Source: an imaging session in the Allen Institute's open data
# Noradrenergic axons surge every few seconds in motor cortex, and a neuron that earns water rides the surges

A mouse was asked to earn water with a single neuron in its motor cortex. Winding between that neuron and its neighbours were axons from the locus coeruleus, the small brainstem nucleus that supplies the cortex with noradrenaline. One might expect such axons to keep a steady background and speak up when a tone sounds or water arrives. They did answer those events, but most of their surges came in between. Roughly every two seconds they brightened by about half or more, across the whole field, and then fell back.

Much of the local circuit rose and fell with them, including the chosen neuron. The water spout it controlled advanced four times faster when the axons were high than when they were low. Yet on four occasions the axons reached some of their highest peaks of the session, the chosen neuron stayed silent, and a different set of cells took over. In this patch of cortex, the shared noradrenergic signal marked when something was happening without specifying which neurons would take part.

## The circuit and the task

Noradrenaline is known to track arousal and to alter how cortex responds and learns. In rats, pairing successful lever presses with stimulation of the locus coeruleus at 10 Hz expands the motor map of the muscles used (Journal of Neuroscience, 2024, PMC10869157). That makes these axons a candidate for telling motor cortex which activity is worth keeping.

A brain–computer interface makes the question concrete, because the activity that earns reward is known exactly. Here each trial began with the spout pulling away and a brief tone. Whenever one cell, the control neuron, grew brighter than a fixed threshold, the spout stepped closer, faster the brighter the cell. Nine steps within ten seconds brought it into the reward zone, where a lick released water. The next trial then waited until the cell had gone quiet. Mice typically improve at this within tens of trials (bioRxiv preprint, 2026, PMC12991118).

The mouse was a head-fixed, 15-week-old female. Her cortical neurons carried a red calcium indicator, jRGECO1a, and her noradrenergic axons a green one, jGCaMP8s. Both were imaged 19 times a second in a field of primary motor cortex 0.56 mm wide. The task normally targets layer 2/3, but neither the depth nor her previous training was recorded. After an easier warm-up she performed 80 trials in 16 minutes and won 48.

The field held 144 clearly active neurons. The axons were too faint to follow well one by one, so their signal is pooled. Percentages are changes in brightness, relative to the running average for axons and to the resting level for neurons. They reflect calcium, and only indirectly spikes or noradrenaline release. All measurements below come from this one session.

## The axons surge together, during and between task events

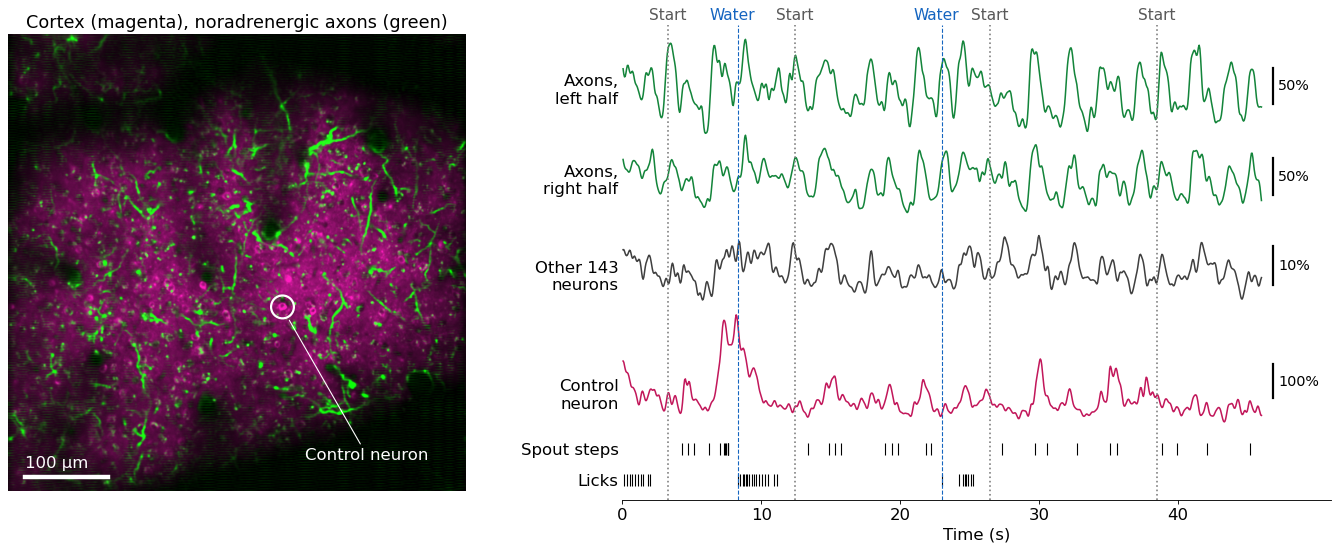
The axons produced about 390 surges. Their median spacing was 2.1 seconds, but they kept no strict time, with most gaps between one and four seconds. A typical surge lasted 0.8 seconds and raised brightness 1.5- to 1.8-fold, from a trough well below average to a peak about as far above it. Two thirds began away from any trial start, reward or lick, in proportion to the time such stretches took up. These were not minor ripples: at least one in six surges in the quiet stretches peaked higher than the typical response to water.

The whole field took part. Axons in the left and right halves had a correlation of 0.80, where 1 would mean identical time courses. When the right half surged, the left half rose 98% of the time. Stretches of axon more than 300 µm apart were as alike as stretches within 100 µm.

Movement of the brain does not explain this. A shift in focus would brighten some axons and dim others, but all 41 well-sampled axon patches varied in the same direction. Inert fluorescent specks, which make up many of the green dots in the picture, changed by about 5%, a tenth of the axons' swing. The tissue shifted sideways by less than 0.1 µm on average.

Other work has found a shared signal in noradrenergic axons up to 4 mm apart, tied to whisker movement and pupil size (eLife, 2023, PMC10238096). The likely source here is likewise a common drive to many locus coeruleus neurons. However, these axons branch widely, and the field could contain the branches of only a few cells.

## The control neuron works during surges

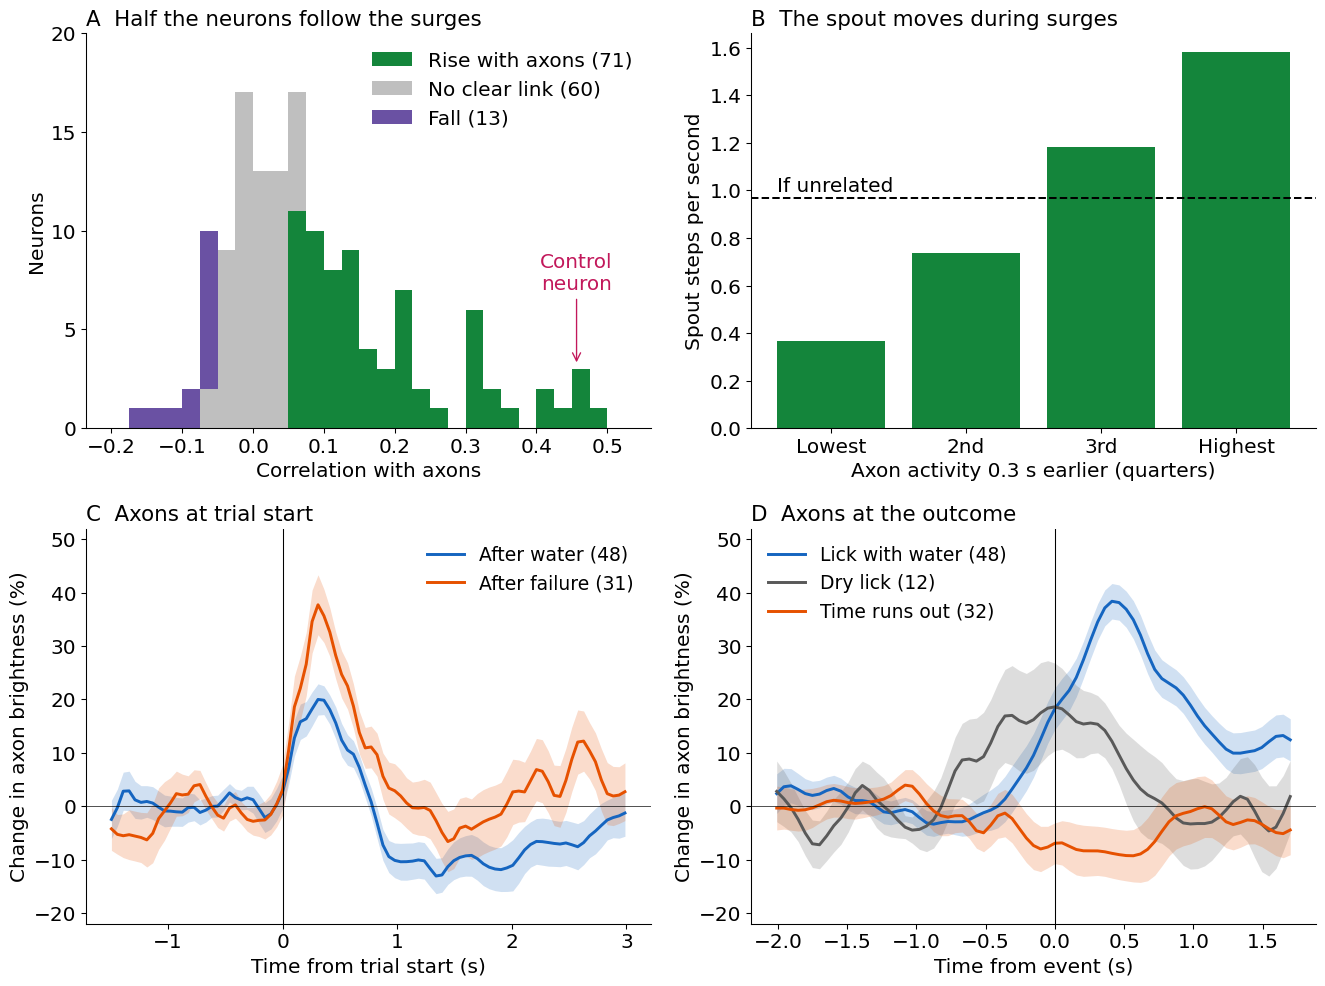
In quiet stretches, away from licking and trial starts, 71 of the 144 neurons rose reliably with the axons and up to 13 fell (panel A). Many of these links were weak. Fifty neurons exceeded the level seen in patches of tissue with no active cell, and 16 had correlations above 0.3. The population average followed the axons more closely than any single cell did, at 0.63. Coupling was a stable trait: cells that followed the axons in the first half of the session did so in the second (correlation across cells, 0.86).

The control neuron was among the closest followers, at 0.46, helped by having the cleanest signal in the field. Its link survived allowance for brain motion and for the glow of surrounding tissue (0.41). Of its 232 bursts, 87% came while the axons were above their median level. The relation was lopsided, since only 31% of surges began together with a burst. High axon activity was the usual setting for a burst but no guarantee of one.

This carried through to the task (panel B). The spout made 1.58 steps per second just after the axons were in the top quarter of their range, and 0.37 after the bottom quarter. The axons both preceded and answered the moving spout. Before the first step after a pause they had already risen by 16%, and the step, which the mouse could probably hear or feel, added 11% within 0.2 seconds. They also rose, by 34%, during 19 bursts with no step, lick or trial start nearby.

The cortex lagged the axons by only 0.05 to 0.1 seconds, a gap that the two indicators' different speeds could produce. That is very quick for noradrenaline, which acts through slow receptors. More probably, both receive a common drive linked to arousal or small movements such as whisking. The face and pupil could not be measured here, so this remains an inference.

## Trial onset recruits the axons but few cortical neurons

When the spout pulled away, the axons responded within about 0.1 seconds, before the tone had sounded (panel C). They brightened by 21% on average over the next half second, rising at 66 of 79 trial starts. One to two seconds later they had sunk 7% below their starting level, a dip that was clear only after rewarded trials. The response did not wear off: it measured 19%, 18% and 25% in successive thirds of the session.

The previous trial seemed to matter. The response was 28% after a failure and 16% after a reward (p = 0.01), although the spout had farther to retreat after a reward. The difference weakened to p = 0.07 once time in the session and the axons' level just before the trial were taken into account, so it is suggestive only.

Locus coeruleus neurons are known to inhibit themselves after firing, through their own α2 noradrenaline receptors (modelled in Brain Sciences, 2022, PMC9221380). That could explain both the dip and the smaller response a few seconds after a water surge. Alternatively, a mouse that has been waiting idly may simply be more startled. Either way, a large response did not predict winning the trial, and no more than five cortical neurons were individually driven by trial onset.

## Drinking drives the axons, but gives no sign of a graded teaching signal

Around a rewarded lick the axons rose in two stages (panel D). They began climbing about 0.3 seconds before the tongue touched the spout, and peaked 0.4 seconds after water was released. The rise averaged 30% and appeared on 44 of 48 rewards. Twelve bouts of dry licking showed a similar early climb but lacked the later peak, averaging 9% over the same window (p = 0.006). The first stage probably accompanies the action. The second could reflect either water or sustained licking, since dry bouts held about three licks in their first second and rewarded ones seven.

The axons did not mark the moment at which the task was solved, which had no cue of its own. On 19 trials the spout entered the reward zone more than a second before the mouse collected. The axons dipped by 12% after its arrival, much as they did after other steps, and rose by 36% at collection. When time ran out on failed trials, also unannounced, they showed only a slight sag that had begun before the deadline.

In another task, cortex-projecting locus coeruleus neurons signal reward prediction errors, the gap between outcome and expectation (Nature, 2026, PMC13754599). Two simple tests found no such grading here. The response was not reliably larger after a long wait since the last drink (rank correlation 0.15). Nor did a large response predict more activity in the control neuron on the next trial (0.06). But water was certain once the spout had arrived, leaving little error to signal, and with 48 rewards small effects would be missed.

## The control neuron is as active during drinking as when it wins

Water and licking dominated the cortical response to the task. In the two seconds after reward, 43 neurons (30%) increased their activity and fewer than a tenth reduced it. The control neuron belonged to the excited group. It averaged 100% above rest in those two seconds. That compares with 85% in the last second of a winning approach, and 29% over all the time it had to move the spout, failures included.

This was more than the tail of the winning burst. On 18 of the 19 trials collected late the cell rose afresh as the mouse drank, on average from 47% to 112%. Half of its total signal came between the spout's arrival and the next trial, a span that covered 28% of the session and by design lasted until the cell fell quiet.

Its average activity roughly doubled from a short rest period to the warm-up, from 21% to 44% above its floor. Ten other cells monitored in both periods changed by eight points or less. That could be fast learning. It could equally be what a drinking-related cell does when water becomes available.

A plausible reading is that the interface had tapped a cell already wired into a circuit for mouth or face movement. If so, the mouse could drive the spout by repeating part of her drinking behaviour, without singling out the cell at all.

## Four times, a different ensemble takes over

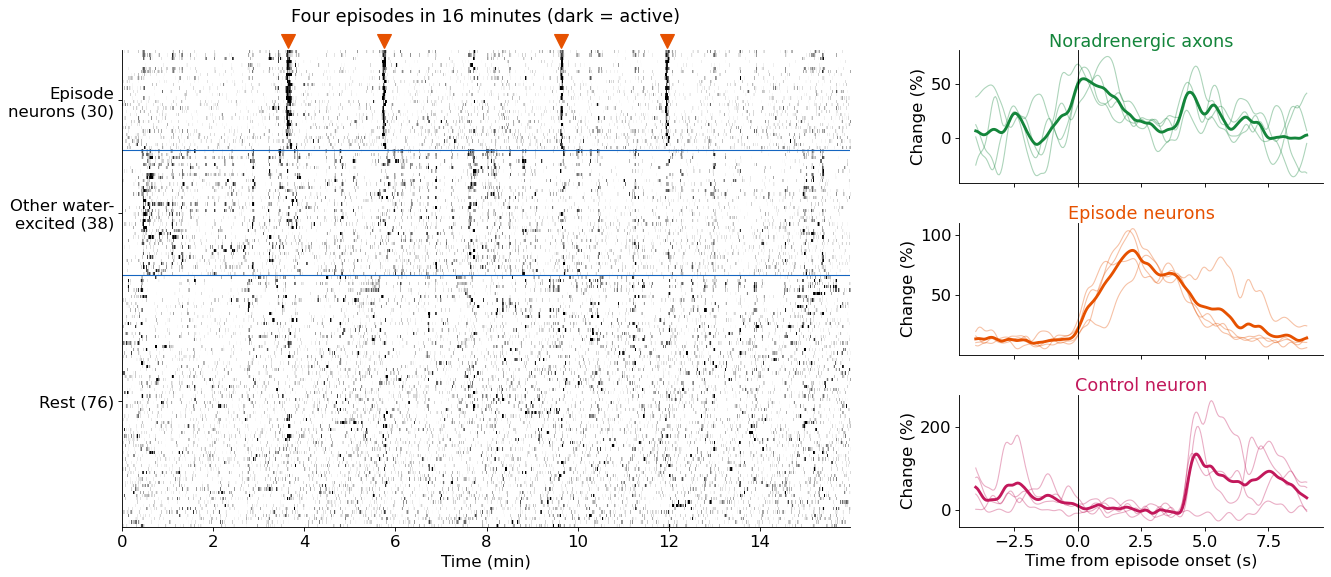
The most unusual cells were almost invisible for most of the session. Four times, two to four minutes apart, the whole field brightened by 24 to 31% in an episode lasting five to six and a half seconds. Thirty neurons, a fifth of the population, were strongly active in at least three of these episodes. They were scattered across the field.

Membership was repeatable. Cells picked from any three episodes had a 71 to 88% chance of joining the remaining one, against 4 to 8% for other cells. One neuron reached 350% above rest, and spent 94% of its strongly active time in or beside the episodes, which made up 4% of the recording. Five of the 30 members were excited by water, not reliably fewer than among other cells. Only seven followed the ordinary surges, compared with 64 of the other 114 neurons.

Each episode opened with a large axon surge. Among 212 well-separated axon peaks in the session, these four were all in the top tenth and included the two highest. The ensemble peaked 1.4 to 2.2 seconds later.

The control neuron, normally among the axons' closest followers, stayed silent. Through the core of the episodes it averaged 2% above rest, against 41% over the whole session. In three of the four it then burst, 4.2 to 4.5 seconds after onset, as the ensemble subsided. This is the clearest evidence that high noradrenergic activity is not enough to drive it.

My guess is that these were bouts of grooming or postural adjustment. The brain shifted by about 2 µm at their onset, too briefly to account for seconds of activity in selected cells, and three of the four involved no contact with the spout. A different motor programme would recruit its own neurons and could suppress those used for drinking, perhaps through local inhibition.

Performance also recovered around them. The mouse won only 3 of the 12 trials leading up to the episodes, then all 12 when counting three trials from each episode onward. A bout of arousal may have re-engaged her. With four events, and a pattern noticed after the fact, this is a lead and no more.

## Performance fades as the neuron dims and the axons lose their rhythm

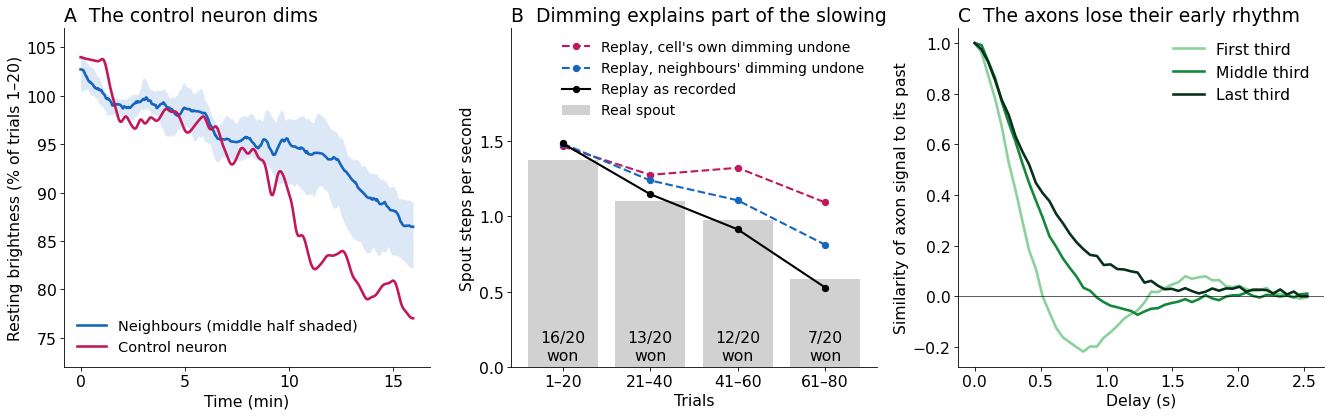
Unlike the typical mouse in this task, this one got worse. She won 16, 13, 12 and 7 trials in successive blocks of 20, and the spout slowed from 1.37 to 0.59 steps per second.

Part of that decline need not reflect effort. Between the first and last blocks the control neuron's resting brightness fell by 19%, against 10% for neighbours within 100 µm (panel A), while the threshold stayed fixed. Similar bursts therefore bought fewer steps. The cell also did less. Relative to its own resting level, its activity during trials slipped from 33% to 27%, and its bursts thinned from 16 to 10 a minute.

Replaying the cell's recorded signal through the spout's rule reproduced 72 of the 80 outcomes. Undoing the dimming it shared with its neighbours removed about 30% of the slowdown, and gave 9 wins in the last block instead of 7. Undoing all its dimming removed about 60% and gave 11 (panel B). The shared part is probably bleaching or a slow drift in focus. The remainder could be optical too, or a real fall in the cell's steady background firing.

The axons changed too, in a way that dimming does not readily explain (panel C). In the first third of the session they had a loose rhythm near 0.6 cycles per second, and a high moment tended to be followed by a low one 0.8 seconds later (correlation about −0.2). By the last third that rebound had gone. The time over which the signal still resembled itself lengthened from 0.27 to 0.42 seconds. Surges were nearly as frequent as before, 24 a minute against 26, but now rode on slower swells.

The axons' average brightness also fell by 23%, which cannot be separated from bleaching. Their responses to trial onset and water held up. One possibility is that an alert mouse keeps the locus coeruleus strongly driven, so that it alternates quickly between firing and self-inhibition. As she becomes sated or discouraged, the drive would weaken and the alternation loosen.

## What this suggests about the circuit

The session shows a broad, fast noradrenergic signal laid over a selective cortex. The axons joined in trial onset, spout steps, drinking, the four episodes and over two hundred moments with no recorded trigger. Cortical neurons were choosier. Hardly any answered trial onset and the episodes had their own ensemble, although two thirds of the cells excited by water also followed the ordinary surges.

That poses a problem for learning. The control neuron's bursts usually coincided with raised noradrenergic activity, whether or not water followed, and so did the activity of dozens of neighbours. If noradrenaline helps this circuit learn, it probably does so by opening repeated windows for change. Some other signal would have to identify which cell earned the water.

